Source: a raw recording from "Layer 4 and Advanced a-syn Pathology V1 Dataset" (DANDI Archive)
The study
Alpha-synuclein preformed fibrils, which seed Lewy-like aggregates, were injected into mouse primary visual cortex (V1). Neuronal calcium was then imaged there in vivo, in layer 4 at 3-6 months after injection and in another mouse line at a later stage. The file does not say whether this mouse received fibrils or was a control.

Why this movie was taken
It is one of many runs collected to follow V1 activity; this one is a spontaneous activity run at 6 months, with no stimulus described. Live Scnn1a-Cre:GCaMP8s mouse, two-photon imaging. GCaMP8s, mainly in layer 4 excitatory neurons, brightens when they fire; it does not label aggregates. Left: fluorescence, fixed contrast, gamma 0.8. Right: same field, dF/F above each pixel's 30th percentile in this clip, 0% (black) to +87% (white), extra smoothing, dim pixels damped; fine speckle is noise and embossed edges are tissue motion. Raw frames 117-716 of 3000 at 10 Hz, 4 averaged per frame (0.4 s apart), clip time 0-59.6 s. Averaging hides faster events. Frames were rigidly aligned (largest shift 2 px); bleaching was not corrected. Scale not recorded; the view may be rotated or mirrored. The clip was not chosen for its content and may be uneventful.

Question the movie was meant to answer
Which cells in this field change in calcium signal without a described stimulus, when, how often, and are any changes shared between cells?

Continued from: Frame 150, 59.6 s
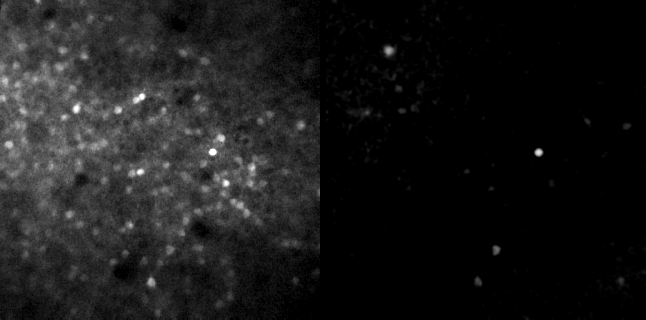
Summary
Layer 4 excitatory neurons pool thalamic and local recurrent input under inhibition. When they spike, calcium enters and GCaMP8s brightens. Without a described stimulus, these cells fired in small, changing sets, and several returned. About a dozen or more somata were raised at 0 s. One lower-edge cell was active, with dips, from the start to about 35 s and again from 58 s, probably by repeated spiking. The soma just above the right-hand cluster had three bouts, at about 1-12 s, 24-29 s and 44 s to the end. Loose groups joined at 18-19.2 s, 24.4-25.6 s and 28.4-29.6 s, a central pair was active at 34.8-37.2 s, a row in the right-hand cluster at 39.2-40.8 s, scattered cells at 44-45.2 s and upper-left neighbours at 53.2-55.2 s. These groupings dissolved within seconds as members followed separate courses. Common input probably starts some of them, with local excitation and inhibition shaping each cell's duration, but the movie cannot separate these causes. The field-wide haze rose and fell repeatedly by about a tenth within 0.4 s. Somata kept their outlines and changed less than the haze, which favours shared neurite activity over focus shifts, with some brightness change not excluded.

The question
The movie answers partly. It clearly shows which somata change and roughly when: the lower-edge cell at 19.2 s, the central pair at 37.2 s, the upper-left group at 55.2 s and the three bouts of the dominant soma. Of about 74 sites with a clear rise lasting a second or more, roughly half rose again within the minute. True firing rates remain unknown, because 0.4 s averaging merges bursts, a percentile baseline can hide steady firing and the brightest cells reach the display limit. Sharing among somata is weak. Only the cluster of onsets around 18-19 s clearly exceeded what independent firing would usually align, and its cells were spread across the field. Overall, neighbours were no more alike in timing than distant cells, except perhaps touching somata, whose signals overlap. The haze is the strongest shared signal. No clear population-wide somatic synchrony appeared, and effects of alpha-synuclein cannot be judged.

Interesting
1. The soma just above the right-hand cluster was silent for 12-16 s between bouts, then stayed raised for over 15 s. It was already bright in raw fluorescence at 0 s, without raised dF/F. It could be hyperexcitable, strongly driven, or poor at clearing calcium, although its earlier bouts did end. Prolonged, recurring elevation is fairly certain; the cause is not. Targeted recording with imaging, then staining for aggregates and reporter level, would test this.

2. The row in the right-hand cluster is weakly raised at 0 s and again around 39-42 s, while single members also fire between, so it may be a loose recurring ensemble. Confidence is low to moderate, since touching somata share signal. Neuropil-corrected correlations across all 3000 frames, compared with time-shuffled traces, would test it.

3. One central cell is active without its touching partner at 18-23 s and 57-59 s but with it around 36-39 s, and the partner fires alone at 44-49 s. Neighbours may therefore share only some inputs, or couple only in certain brain states. Confidence is moderate for the difference and low for its cause. Pupil and running records, plus single-cell optogenetic activation, would help.

